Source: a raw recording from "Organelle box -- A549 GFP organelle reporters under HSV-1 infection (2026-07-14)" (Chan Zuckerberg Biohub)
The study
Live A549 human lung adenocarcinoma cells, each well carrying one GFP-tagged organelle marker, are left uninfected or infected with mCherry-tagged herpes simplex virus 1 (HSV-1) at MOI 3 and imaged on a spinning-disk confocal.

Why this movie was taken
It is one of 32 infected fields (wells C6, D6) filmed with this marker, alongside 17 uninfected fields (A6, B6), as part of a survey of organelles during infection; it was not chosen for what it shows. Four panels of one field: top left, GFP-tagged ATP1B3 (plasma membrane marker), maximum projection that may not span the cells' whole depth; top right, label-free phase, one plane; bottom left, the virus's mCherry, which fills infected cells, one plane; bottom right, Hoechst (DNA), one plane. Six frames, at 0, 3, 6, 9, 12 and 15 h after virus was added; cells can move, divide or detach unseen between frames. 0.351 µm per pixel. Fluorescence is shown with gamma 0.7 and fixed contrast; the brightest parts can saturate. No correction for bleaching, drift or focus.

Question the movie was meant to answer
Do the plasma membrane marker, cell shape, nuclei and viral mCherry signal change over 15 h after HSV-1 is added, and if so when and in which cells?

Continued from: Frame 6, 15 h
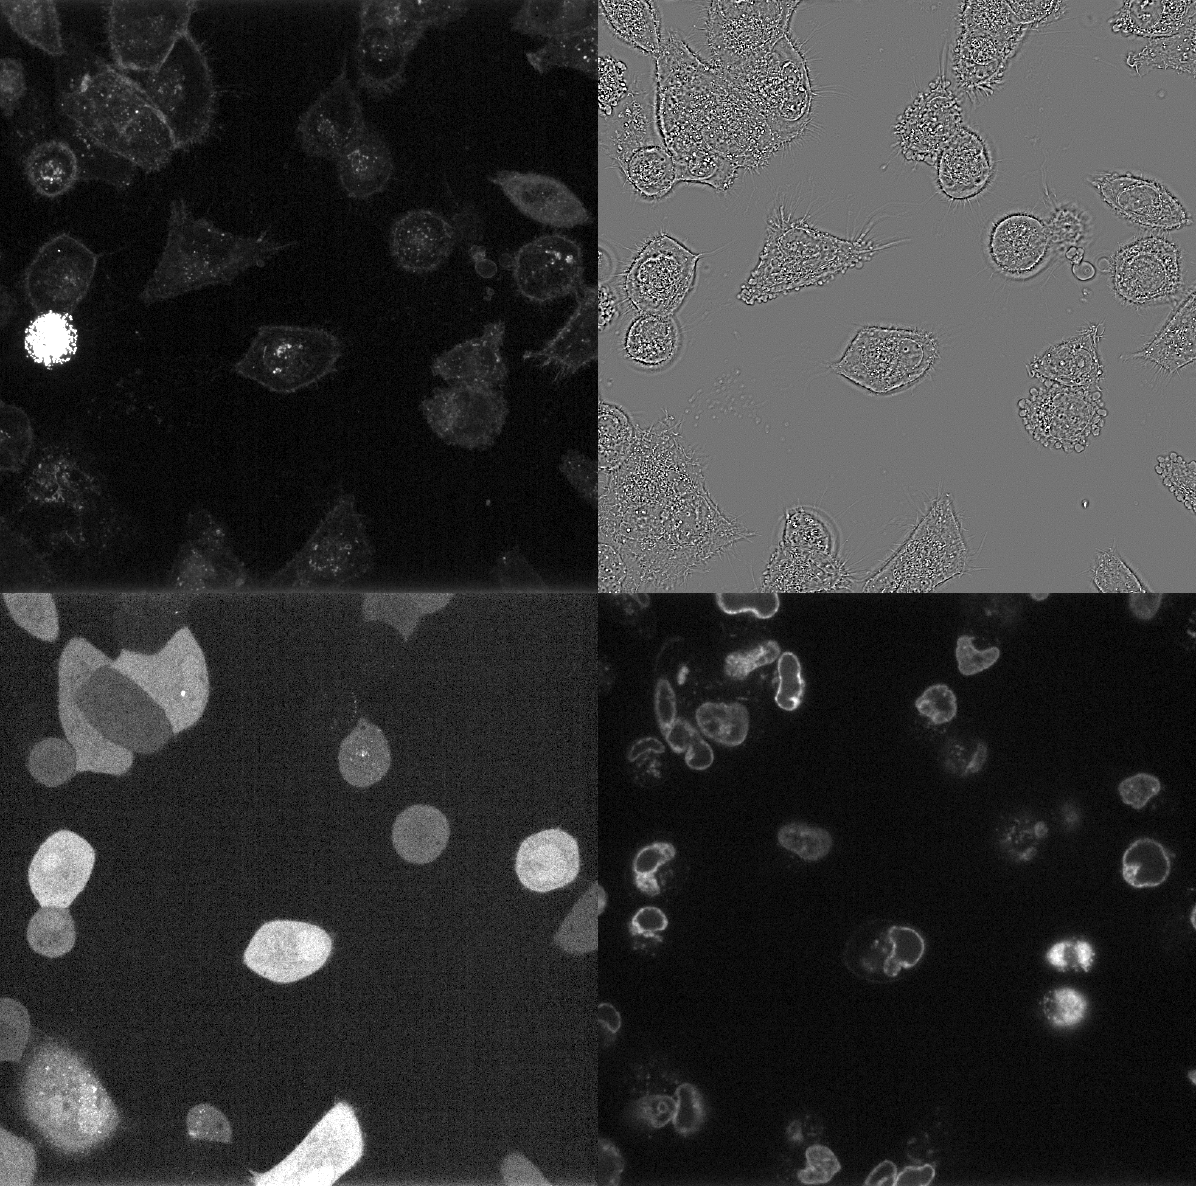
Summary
HSV-1 delivers its DNA to the nucleus, expresses its genes and builds replication compartments there; in other work these push host chromatin to the rim (PMC6832731). No cell carried visible mCherry at 0 or 3 h, although the gap cell rounded by 3 h and already had a Hoechst-bright nuclear rim. Viral expression appeared in four cells at 6 h, about eight at 9 h and about twenty at 12 h. Between 12 and 15 h the number hardly rose; the positive cells brightened instead. Onset was therefore staggered over several hours, as also reported with another mCherry HSV-1 (PMC5671993), perhaps reflecting viral dose or host state.

Chromatin became marginated in many positive cells, probably as replication compartments grew. The islands broke up from 6 h as cells retracted and many rounded, though the gap cell later flattened again while strongly positive. ATP1B3 continued to outline infected cells but its typical signal over cells fell steadily to about a quarter, while internal puncta became prominent in a few. Twice, a positive outline came to enclose two nuclei that had been in separate cells, which suggests fusion.

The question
The movie, read beside uninfected fields, answers most of it. Viral mCherry is absent at 0 and 3 h, appears at 6 h and increases through 15 h; uninfected fields stay dark throughout. Nuclei change most convincingly in positive cells, with dim interiors and chromatin rims at 6–15 h, although the gap cell's rim precedes its mCherry. Nuclei brighter at the rim than the centre make up roughly a fifth to a half of those measured from 6 h, against at most 8% in three uninfected fields. Cell shape changes from 3 h in positive and negative cells. Here and in two other infected fields cells cover less ground over time, whereas uninfected cells close their gaps and still show mitotic figures, so retraction goes with infection of the well even in cells without reporter.

ATP1B3 falls to 24–27% of its 0 h level by 15 h in the three infected fields but only to 59–82% in the uninfected ones, so bleaching alone cannot explain it. The loss is under way by 6 h and includes negative cells such as the triangular one. Host shutoff is a plausible cause: vhs cleaves host mRNAs (PMC7925104), and proteomics found many host proteins reduced late in HSV-1 infection (PMC7539533). Focus, cell height and projection depth could contribute, and the movie does not identify the cause in any one cell.

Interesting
1. One cell of the left pair went from ordinary ATP1B3 at 9 h to saturating puncta at 12 and 15 h, while its more strongly mCherry-positive partner did not. This could mean endocytic accumulation, blocked secretion or dying-cell autofluorescence. The change is certain, the cause is not. Surface ATP1B3 antibody, LAMP1 and Golgi markers, a death dye and untagged infected cells would separate these.

2. In the upper-left island by 9 h, and in the lower-left group by 15 h, one mCherry-filled outline enclosed two nuclei that had lain in a positive cell and a negative neighbour. Fusion would carry reporter into a cell that never switched it on, so counting mCherry cells could overstate independent onsets. I am moderately confident; overlap is the main alternative. Imaging every few minutes with z-stacks and a fusion reporter would test it.

3. The triangular central cell and the spindle-shaped upper-right cell stayed mCherry-negative, with chromatin still textured, through 15 h. The triangular one nevertheless lost most of its ATP1B3, which hints at infection without reporter or an effect from neighbours, while the spindle cell kept much more. Negativity is clear, resistance speculative. Staining for viral DNA and ICP4 and longer imaging would distinguish these.

